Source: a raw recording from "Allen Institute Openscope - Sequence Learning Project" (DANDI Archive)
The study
Head-fixed mice on a running wheel passively watch three 2 s greyscale natural movie clips (A, B, C) while two-photon microscopy images four visual cortical areas at two depths each. Training sessions repeat A-B-C for 50 min, then give 20 min of random order. The study asks whether cortical neurons come to predict a learned sequence, and whether this is common to several areas.

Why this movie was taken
It is one of many recordings, not chosen for its content, and may be uneventful. Awake female mouse 687158 (127 days; Cux2-CreERT2;Camk2a-tTA;Ai93), anteromedial visual cortex (AM), 250 µm deep, 54 min into its first A-B-C training session on record, in the random-order part. GCaMP6f in upper-layer excitatory neurons brightens when a cell fires. Left: fluorescence, fixed contrast. Right: same field as dF/F against each pixel's clip median, black 0% to white +48%; flickering speckle is noise. Four raw frames averaged per frame (about 0.42 s), smoothed, motion-corrected by the authors; 1.19 µm per pixel; 0 to 59.33 s. Onsets (s), each lasting 2 s: A -1.2, 6.8, 12.8, 34.8, 56.8; B 10.8, 22.8, 28.8, 30.8, 32.8, 36.8, 38.8, 40.8, 50.8, 52.8, 54.8, 58.8; C 2.8, 16.8, 20.8, 26.8, 42.8; grey screen at the other 2 s steps. Running: 0 cm/s, except about 1 at 36-45 s and 2 at 48-51 s.

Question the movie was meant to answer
Which cells, if any, change in brightness, when, and is there any relation to the clips, grey screen or running?

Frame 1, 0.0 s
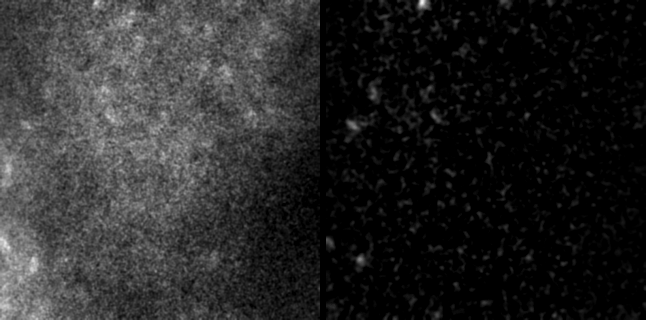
Upper-layer excitatory neurons of the anteromedial visual area fill this field. These pyramidal cells combine visual input from primary visual cortex and thalamus with feedback from other cortical areas. Cux2 and Camk2a drivers restrict GCaMP6f to them. When a cell fires, calcium enters through voltage-gated channels and the indicator brightens within a few tens to hundreds of milliseconds, then fades over roughly a second, so each 0.42 s frame blends spikes with the recent past. In other studies, upper-layer firing is sparse, and any one clip drives only a minority of cells.

The mouse has just seen about 50 minutes of A-B-C repeats. Random order now breaks that sequence, which can separate responses to a clip's content from responses to its expected place.

At this moment the mouse is still and clip A is in its second half. The population is mostly quiet: only a few soma-sized spots stand above their own medians, the strongest at the field's edge, with weaker ones near the left side. These cells have probably fired recently, but one frame cannot tie them to clip A. The diffuse, uneven baseline fluorescence probably reflects neuropil, expression and overlying vessels more than activity.

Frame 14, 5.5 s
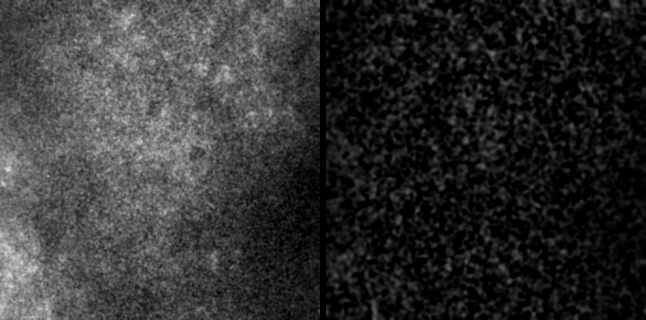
Firing stays sparse and passes from cell to cell. The neurons active at the end of clip A fall silent at different times: the strongest, at the field's edge, fades gradually and is near baseline by about 2.5 s, while one near the left side stays raised to 1.7 s, into the grey screen, and is gone by 2.1 s. That persistence exceeds a single brief transient, so the cell probably kept spiking after clip A ended.

A small lower-left neuron brightens at 2.9 s, just as clip C begins at 2.8 s, and is silent again one step later. A second neuron, near the middle, rises at 3.4 s, about 0.6 s into C, peaks at 3.8 s and has almost returned to baseline by 4.6 s, as expected for a short burst. Either may respond to C, but one presentation cannot separate this from spontaneous firing.

At 5.5 s, on grey, no soma stands out, yet fluorescence rises by about 3% across the field for one step. The cells stay in place and their outlines stay as sharp as before, so a focal shift is not supported. A brief shared input to the neuropil is possible, as is an instrumental fluctuation. The mouse is still, so running is not the cause.

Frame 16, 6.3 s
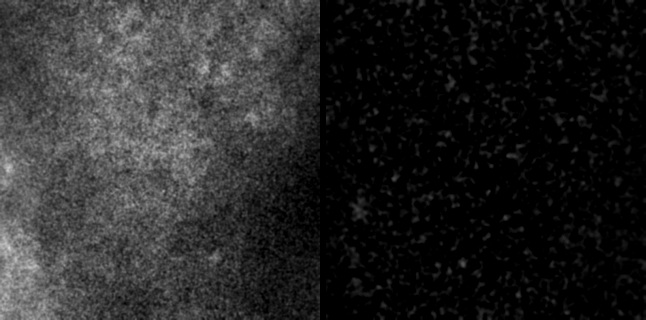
The population falls back to near-silence on the grey screen before clip A returns at 6.8 s. The diffuse rise at 5.5 s has largely gone by 5.9 s and the field is darker still at 6.3 s. GCaMP6f can lose a small signal that quickly, so a short, shared input to the neuropil remains possible. The cells neither move sideways nor blur as the signal falls, so tissue moving out of focus is a poor explanation; a brief fluctuation in excitation light would look much the same.

One soma-sized spot in the upper middle of the field brightens weakly at 5.9 s and is lost by 6.3 s. If it is a neuron, it probably fired a few spikes, about a second after clip C ended, so it could be a late response or spontaneous firing. Single spikes are mostly missed in this mouse line at such a wide field of view (PMC8060029), so silence here means no burst rather than no spikes. A fainter patch near the left side at 6.3 s barely exceeds the noise. The mouse is still, and nothing here shows the cells anticipating clip A.

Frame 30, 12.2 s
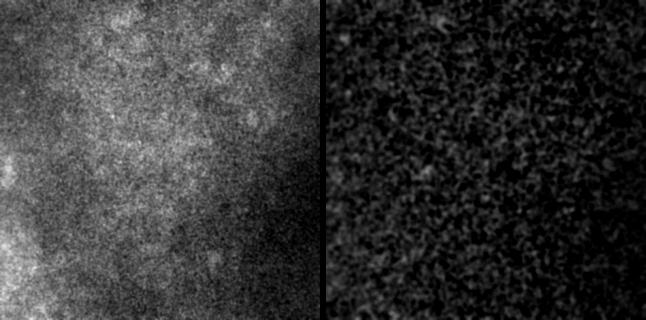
A few neurons fire briefly around the second clip A, without a shared response. The field is nearly silent 0.4 s into the clip. By 8.4 s, late in A, one soma-sized spot toward the upper left and a weaker pair in the upper middle have risen, and all are lost or nearly so by 9.3 s. The strong cell at the field's edge seen late in the first A is not evident at 8.4 s, which weakens any link between that cell and A's content, though cortical responses often vary between trials.

The clearest event comes on grey. A compact cell low and right of the middle brightens sharply at 9.7 s, about 0.9 s after A ended, and fades through 10.1 s to near baseline by 10.9 s, as after a short burst. Two fainter spots, below the middle and at the upper right, peak just before it at 9.3 s. These cells could be responding to A's offset or firing spontaneously.

Clip B evokes no clear somatic response at 11.4 s. At 12.2 s fluorescence rises by about 4% over the whole field for one step. Cell outlines stay put and stay sharp, so shared neuropil input to B or an instrumental fluctuation explains it better than a focal shift. The mouse is still.

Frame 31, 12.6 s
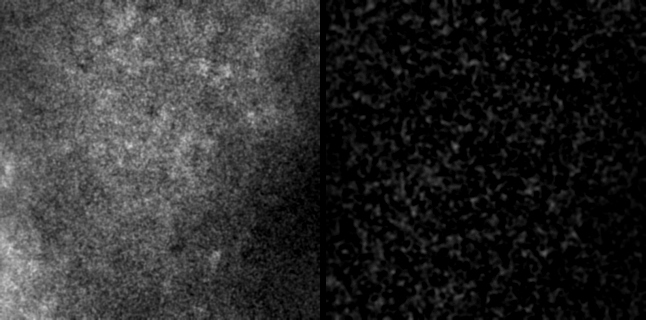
The population settles back to near-silence as clip B ends, with no neuron firing strongly enough to stand out. The diffuse rise at 12.2 s is mostly gone by 12.6 s across the field, and the small patches that rode on it, including one left of the middle, sink into the noise with it.

Loss within one 0.42 s step, while B is still playing, argues against sustained neuropil drive by the clip, though a brief shared input could decay this fast. The rise is larger where the tissue is brighter, as expected if the labelled neuropil or the light exciting it changed briefly. The cells show no movement sideways and no change in sharpness, so a shift through the focal plane has no support here. This first B therefore gives no clear somatic response in these neurons.

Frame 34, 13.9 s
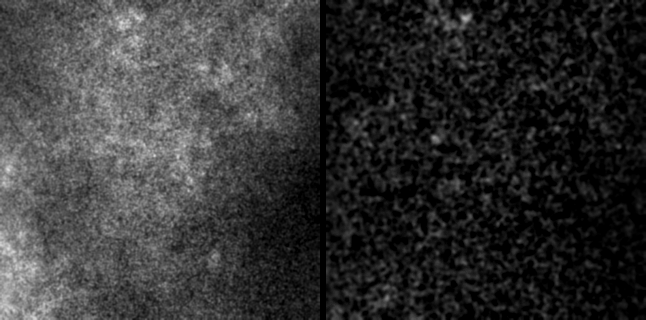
The population stays nearly silent through the switch from B to A, and a few cells may then fire about 1 s into the clip. At 13.0 s, 0.2 s after A's onset, no soma stands out, and at 13.5 s only weak specks right of the middle and lower down barely exceed the noise. By 13.9 s two compact, soma-sized spots have risen, one near the upper edge and one left of the middle. If these are neurons, each probably fired a few spikes within the last half second. They could be responding to a feature of A, but one frame cannot show that. The upper one lies close to, but apart from, the edge cell of the first A.

A diffuse rise of nearly 4% comes with them. Similar rises have now come on grey, during B and during A, so no single clip explains them. The cells again stay in place and in focus. Brief shared neuropil activity is possible, and so is an instrumental fluctuation, which would lift weak spots with everything else. The mouse is still.

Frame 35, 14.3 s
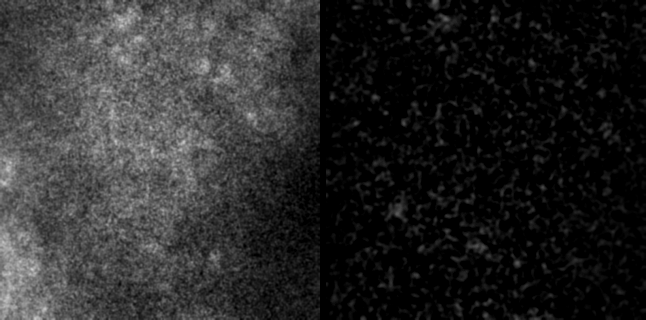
The population returns to near-silence while clip A is still playing, about 1.5 s after onset. Both compact spots seen at 13.9 s are gone or nearly so: the one left of the middle has sunk into the noise, and only a faint smudge remains near the upper one. GCaMP6f can lose the signal from a few spikes this fast, so brief firing is possible. The diffuse rise vanished in the same step, however, and whatever lifted the whole field would also have lifted these two spots, which weakens the case that they were responses to A. Tissue moving back into focus is not needed: the cells are no sharper now than at 13.9 s.

Weak patches low in the field, one toward the left and one nearer the middle, barely exceed the noise; they may be a few spikes or neuropil. The mouse is not running, and no cell shows sustained drive by A.

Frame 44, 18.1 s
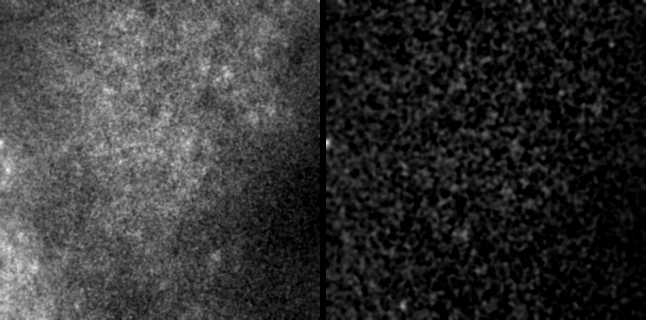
A few neurons fire around the return of clip C, after near-silence on grey at 15.1 and 15.6 s. Two soma-sized spots, right of the middle and low in the field, appear at 16.0 s with a weaker diffuse rise. The right-hand one grows brighter at 16.4 s as that rise recedes, so it probably fired a short burst on grey; both have faded by 16.8 s.

One lower-left neuron brightens from 16.8 s, as C begins, peaks at 17.3 s, half a second in, and is weak by 17.7 s. It is the same cell that brightened as the first C began at 2.9 s. Two onset responses in two Cs hint at a C preference, though two coincidences remain possible.

Just below and right of the middle, a compact cell peaks at 17.3 s and dims at 17.7 s, with a broader patch in the upper middle at 17.7 s. The first C's mid-field neuron lies about 80 µm away and stays quiet, so that earlier response does not repeat.

A spot at the left edge is bright at 17.3 and 18.1 s, but the edge cuts it off. At 18.1 s another diffuse rise passes over the field without blurring it. The mouse is still.

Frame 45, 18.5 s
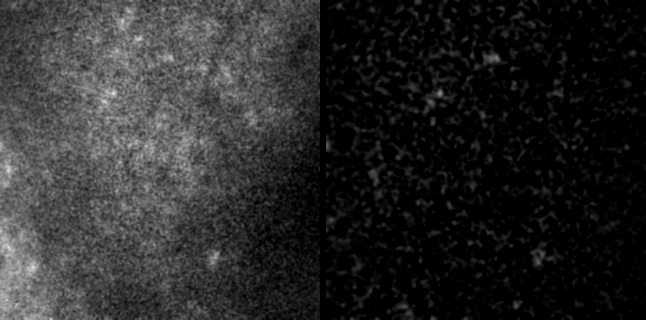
A few neurons fire weakly late in clip C, about 1.7 s after onset. The diffuse signal present at 18.1 s falls across most of the field by 18.5 s, yet several compact spots rise against it: a close pair in the upper left, one in the upper middle, one low and right of the middle, and a fainter patch toward the left. The low cell and the upper-left pair also brighten in the raw fluorescence, so these are probably real cell bodies.

A uniform change cannot explain spots that brighten while their surroundings dim. The cells have not moved and the fine detail of the baseline has not changed measurably, so modest firing is likelier than a focal shift, although each spot is only just above the noise. The spot at the left edge has largely faded. The mouse is still. These late spots match no cell seen at the same moment of the first C, so they show no repeatable late response.

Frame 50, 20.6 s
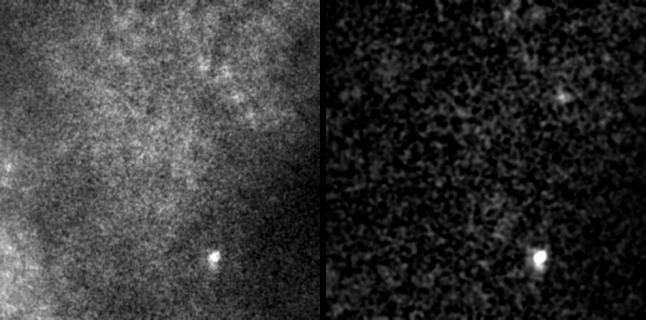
One neuron, low and right of the middle, fires a strong burst on the grey screen, the clearest single-cell event so far. It is the cell that was weakly raised late in clip C. It stays weak at 18.9 s, then brightens abruptly by 19.4 s, about half a second after C ended, reaching roughly 60% above baseline and standing out in raw fluorescence while its surroundings stay dark. A focal shift cannot easily explain so local a jump, so its weak rise from 18.5 s was probably a few early spikes.

The signal shrinks at 20.2 s and grows again by 20.6 s, so the cell must have fired afresh after the main burst. It could be responding to C's offset, but no such burst followed the first C, so spontaneous firing is equally plausible.

At 20.6 s a diffuse rise returns, again on grey, and a spot at the upper right brightens with it. The cells stay in place and no blurring accompanies the rise, so that spot may have fired briefly or may simply ride on it. The mouse is still.

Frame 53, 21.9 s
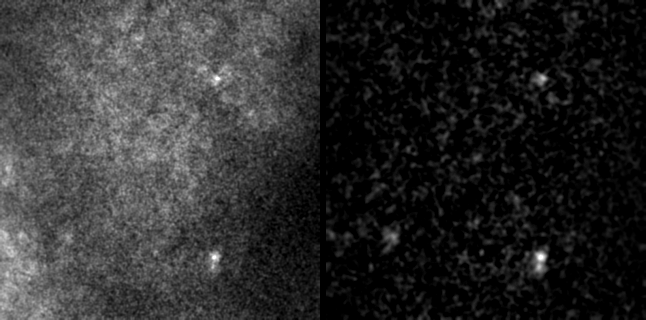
Several neurons fire in quick succession as clip C returns at 20.8 s, the densest run of distinct somatic events so far. At 21.0 s, 0.2 s into C, the lower-left neuron is bright; it fades through 21.5 s and is gone by 21.9 s. It is the same cell that fired as each of the two earlier Cs began, within about half a second of onset, and it has been quiet in A, B and grey. This is the best sign so far of a repeatable clip response, though three short events could still coincide by chance.

A neuron at the upper edge brightens from 21.0 to 21.5 s, then falls silent, and an upper-right cell rises at 21.9 s. Neither fired in the earlier Cs. These events are local and outlast the diffuse rise, so they are probably real firing.

The strongly active low cell peaks again at 21.0 s, stays bright through 21.5 s and clearly dims by 21.9 s. Because it began on grey, C did not start this firing. No mid-field neuron repeats the earlier responses to C. The mouse is still.

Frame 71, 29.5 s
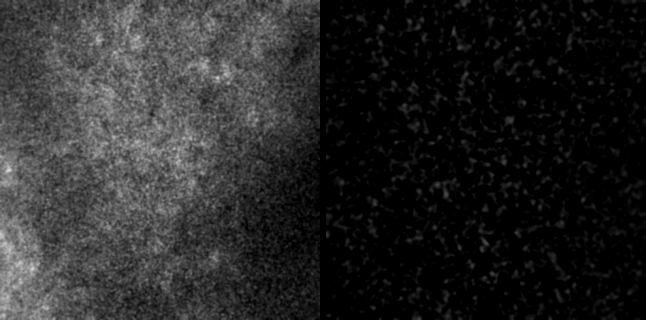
One neuron in the upper left fires a strong double burst that begins in clip B and resumes on grey. It is silent at 23.1 s, 0.3 s into B, rises at 24.0 s and saturates the dF/F scale by 24.4 s, while its surroundings barely change. It dims at 25.2 s and then jumps again to a second peak at 26.1 s, more than a second after B ended, before falling away by 26.9 s. The second jump means fresh spiking without a clip. The first B gave no such signal, so a response to B is unreliable at best.

An upper-right neuron, just rising as C was playing, peaks at 22.3 s and is weak by the time B begins. The low cell's long episode ends, weakening through 23.1 and 24.4 s and lost by 25.7 s. Two weaker spots low in the field at 24.4 s are brief.

Clip C's return at 26.8 s evokes only a faint spot near the lower left edge at 28.2 s. It is not the lower-left neuron that fired at the onset of the three earlier Cs, and that cell stays silent, so its response to C is unreliable. At 29.5 s, 0.7 s into the next B, the population is near-silent. The mouse is still.

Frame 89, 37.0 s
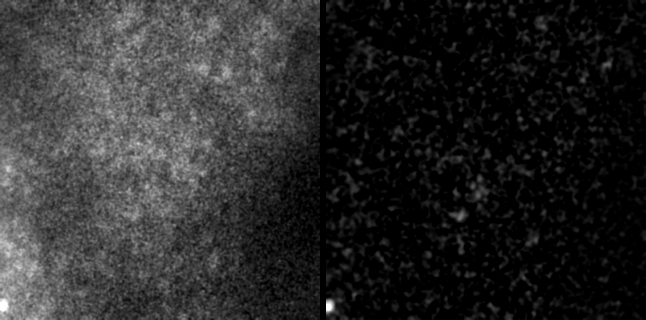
Different neurons fire single strong bursts in turn, and B clips do not yet drive any of them reliably. In the first of three consecutive Bs, the neuron at the lower left edge flashes at 30.3 s, 1.5 s into the clip, and is gone one step later. The second B brings only a weak mid-field rise. In the third, an upper-left neuron rises at 33.2 s, saturates the dF/F scale at 33.7 s, 0.9 s into the clip, and fades by 34.9 s; a left-side cell fires at the same moment. This upper-left neuron is not the one active at 24.4 s, which lies nearly 60 µm away, and it was silent in the four earlier Bs.

Clip A then brings a sharp, local burst in a right-side neuron at 35.3 s, half a second in, nearly gone by 35.8 s, just after a weaker upper-edge rise at 34.9 s. Neither cell fired in the earlier As.

The lower-left-edge neuron saturates again from 36.2 s, during A and before B begins at 36.8 s, with two weak cells below the middle. B did not start this firing. Slow running begins at about 36 s, so arousal is an alternative. It is not the lower-left cell that fired at C's onset.

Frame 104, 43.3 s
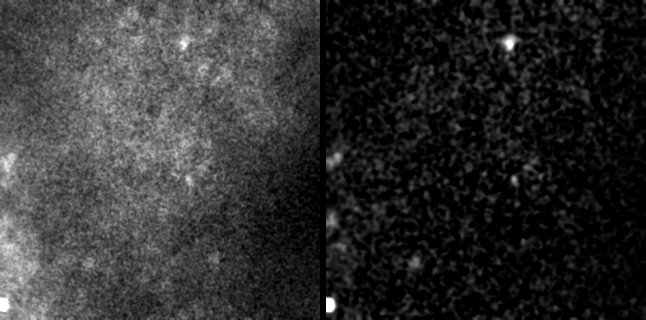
The upper-left neuron that fired in the last B now responds in each of three consecutive B clips, a clear sign of a B preference. It rises by about 0.6 s into the first and peaks at 38.3 s, dips, peaks again at 39.6 s (0.8 s into the second), falls to near baseline by 40.8 s, and saturates the dF/F scale from 41.7 to 42.1 s in the third. By 43.3 s, 0.5 s into C, it is silent. Its dips fall at the clip boundaries, so each B brings fresh spiking. With the B at 32.8 s this makes four in a row, although the four before that failed.

The lower-left-edge neuron follows another rhythm. It stays strong to 40.4 s, weakens, and saturates again from 42.5 s, just before C begins, so no clip clearly controls it. A left-side cell peaks at 41.7 s, 0.9 s into B, as it did in the B at 32.8 s. A low right-hand cell is raised from 38.3 to 40.0 s, and an upper-middle cell fires as C begins, peaking at 43.3 s. Slow running spans all of this, so raised arousal could contribute.

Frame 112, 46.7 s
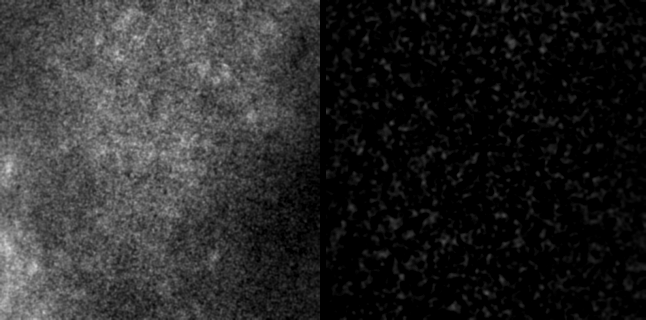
The cells active during clip C fall silent in turn, and the population is quiet on grey by 46.7 s. The upper-middle neuron fades from 43.3 to 44.6 s and is lost at 45.0 s, then brightens again to a second peak at 45.9 s, on grey, and is gone by 46.7 s. The new rise is local, and the field neither moves nor blurs, so it is probably fresh spiking without a clip.

A neuron just below and right of the middle, weakly raised from 42.9 s, jumps at 44.6 s, 1.8 s into C, and nearly vanishes by 45.0 s. It may be the cell seen half a second into C at 17.3 s. It was also weakly raised in B at 39.1 s, so a C preference is only tentative. The lower-left-edge neuron's burst collapses between 44.2 and 45.0 s. A left-edge cell above it fires at 43.8 s.

The upper-edge neuron that was active late in the first A fires from 45.0 to 45.9 s, just after C ends. A cell left of the middle fires briefly at 45.9 s. The lower-left neuron of the earlier C onsets stays silent, its second failure in a row.

Running stopped at about 45 s, so falling arousal could contribute to the quiet, as could the lack of a clip.

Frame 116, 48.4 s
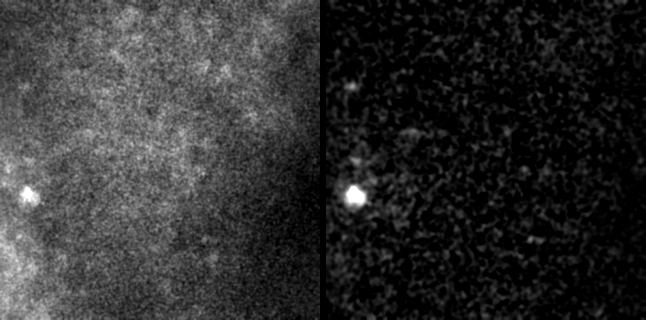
One neuron near the left edge, below mid-height, fires one of the strongest bursts so far, on grey more than 3 s after clip C ended. It is silent through 47.5 s, bright at 48.0 s, and larger and brighter in both raw fluorescence and dF/F by 48.4 s. GCaMP6f rises faster than this, so the cell probably kept spiking, unless the burst began late in the 48.0 s average. The jump is confined to the cell, so a focal shift is unlikely.

The mouse starts running again at about 48 s, so movement or rising arousal could drive the burst. In other mice, AM cells more often fall than rise in activity with running while a stimulus is shown, and vary more without one (PMC8967903), so running predicts no simple increase here. The timing is too coarse to order the two, and spontaneous firing remains possible. A weaker cell higher on the left side rises at the same step and persists. The background also climbs by about 2% from 46.7 to 48.4 s, but most neurons stay quiet.

Before that, a small spot low and right of the middle peaks at 47.5 s and fades, probably a few spikes before running began. The same cell was weakly active as slow running began near 36.6 s.

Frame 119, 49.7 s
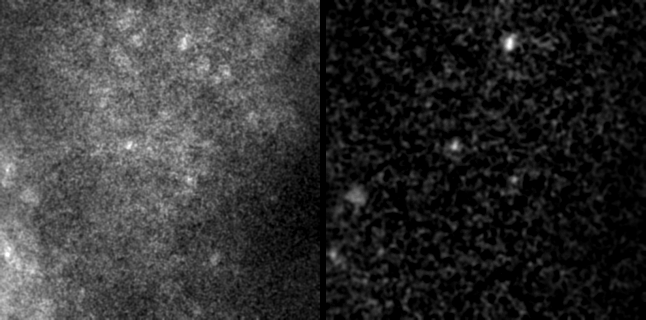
Neurons fire one after another while the mouse runs on grey, with no visible stimulus for more than 4 s. The left-edge cell still saturates the dF/F scale at 48.8 s, then dims by 49.2 s and is faint by 49.7 s. This fall fits GCaMP6f clearing calcium after spiking stopped at about 48.8 s.

As it fades, a compact cell left of the middle appears at 48.8 s, peaks at 49.2 s and weakens by 49.7 s, also visible in raw fluorescence, so it probably fired a short burst. It is the mid-field neuron that fired during the first C at 3.8 s, so it too fires without a clip. The upper-middle neuron active around 43.3 and 45.9 s follows, weak at 49.2 s and bright at 49.7 s. Its neighbours do not brighten with it, and there is no sign of a change in focus.

Running could raise the excitability of these cells, but their staggered timing and the silence of most others argue against a common running signal; spontaneous firing is equally plausible. The weaker cell higher on the left is gone by 48.8 s, so its activity was brief.

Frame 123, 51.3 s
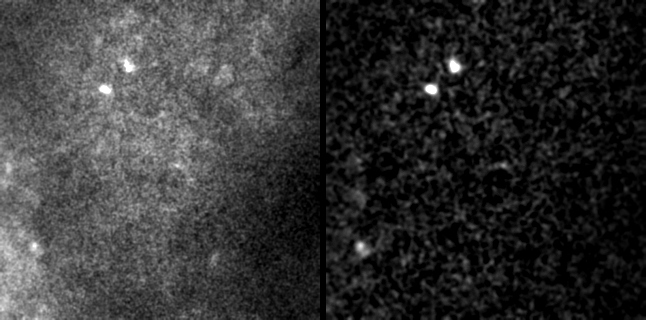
Two neighbouring upper-left neurons fire strong bursts as clip B returns at 50.8 s, ending more than 5 s without a clip. The lower of the pair is the B-preferring neuron of the previous four Bs; it saturates the dF/F scale at 50.9 s and stays there at 51.3 s. Its partner, silent until now in every B, joins at 51.3 s, 0.5 s into B, when a lower-left cell also brightens. All three stand out in raw fluorescence, so these are probably real spikes. A fifth B in a row strengthens the preference. The neuron was already faintly raised on grey from 50.1 s, however, and its jump came earlier in the clip than before, so some of its firing may have begun before B.

Grey-screen activity hands over just before. The upper-middle neuron fades from 49.7 s and is weak by 50.5 s, when a cell below it fires briefly, with a weaker one low in the field. Both have largely faded by 51.3 s.

The background has climbed to about 3% above its median by 51.3 s, its longest sustained rise so far. Running spans this rise and ends at about this time, so arousal could contribute to it and to the bursts, as could spread from local neuropil activity.

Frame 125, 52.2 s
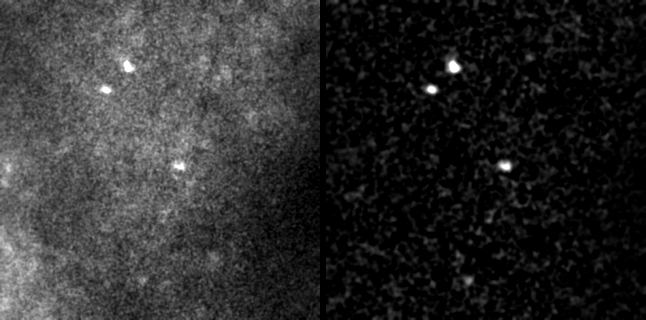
The upper-left pair stays strongly active well into clip B, while a third neuron joins and a lower-left one drops out. Both paired cells still saturate the dF/F scale at 52.2 s, 1.4 s into B, although the lower one's signal has shrunk since 51.8 s. That suggests its firing is waning while its neighbour probably keeps spiking; saturation hides the true peaks, so slow clearance of a large calcium load could contribute.

A neuron just below and right of the middle, barely raised at 51.3 s, climbs through 51.8 to 52.2 s in both raw fluorescence and dF/F, so it is probably firing repeatedly. It lies about 20 µm from the cell seen in C at 44.6 s and is a different neuron, so it says nothing about that cell's preference. Its rise comes after running ended.

The lower-left cell fades by 51.8 s and is lost by 52.2 s, as after a short burst. A cell low in the field peaks at 51.8 s. The background falls back to near its usual level by 52.2 s while B is still playing and these cells still fire, so the diffuse rise tracks neither the clip nor the bursts.

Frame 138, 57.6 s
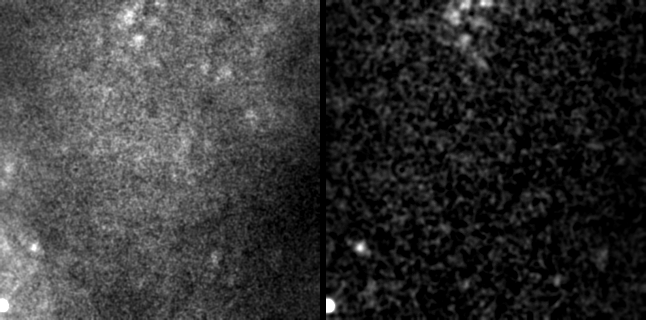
The B-preferring upper-left neuron fires through two more B clips, making seven in a row. It nearly vanishes at 53.0 s, rises again by 53.4 s (0.6 s into the second B), stays active into the third, and is strongest around 56.4 s. It dims at A's onset at 56.8 s and is lost by 57.6 s. A neighbour to its left peaks at 53.9 and 56.0 s, about 1.1 to 1.2 s into each B. The mouse is now still, so running is not needed to explain this. The first four Bs failed to drive it, so the response probably depends on brain state as well as on the clip.

The pair and the mid-field cell dim together at 53.0 s, but the lower-left-edge neuron is brightening then, so they probably stopped firing. That neuron peaks at 53.4 s, fades, and saturates again from 56.4 s, late in B, on into A. The lower-left cell is bright from 55.5 s and fading by 57.6 s.

At 57.6 s several upper-edge somata brighten as A plays, on top of a diffuse rise of about 2%. The rise is strongest near them and nothing blurs, so a burst of local activity is likelier than tissue movement.

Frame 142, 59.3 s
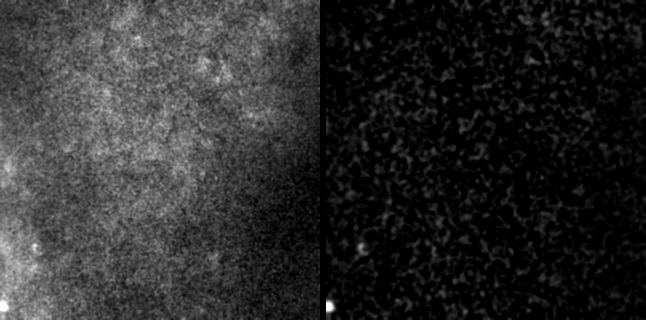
One upper-edge neuron probably fires a short burst during clip A. Already part of the cluster at 57.6 s, it saturates the dF/F scale at 58.1 s, 1.3 s into A, and stands out in raw fluorescence, although the diffuse rise and most of the cluster have gone. It fades sharply by 58.5 s and is lost by 58.9 s. A second cell, cut by the edge, fires with it. The first was also weakly active at the start of the previous A, at 34.9 s, but at a different moment of the clip, so A preference is unproven.

A weak upper-left spot at 58.5 and 58.9 s may reflect a few spikes. The second lower-left cell nearly vanishes by 58.1 s and faintly returns at 59.3 s, probably through renewed firing. The lower-left-edge neuron stays saturated into B, its bright area shrinking, so its long episode is probably waning.

The B-preferring upper-left neuron is silent 0.5 s into the last B. It had already risen by about this point in the seven Bs before, so this response is late or has failed. Overall, firing is sparse and staggered, with one neuron preferring B in the second half and no uniform population response to clips, grey or running.

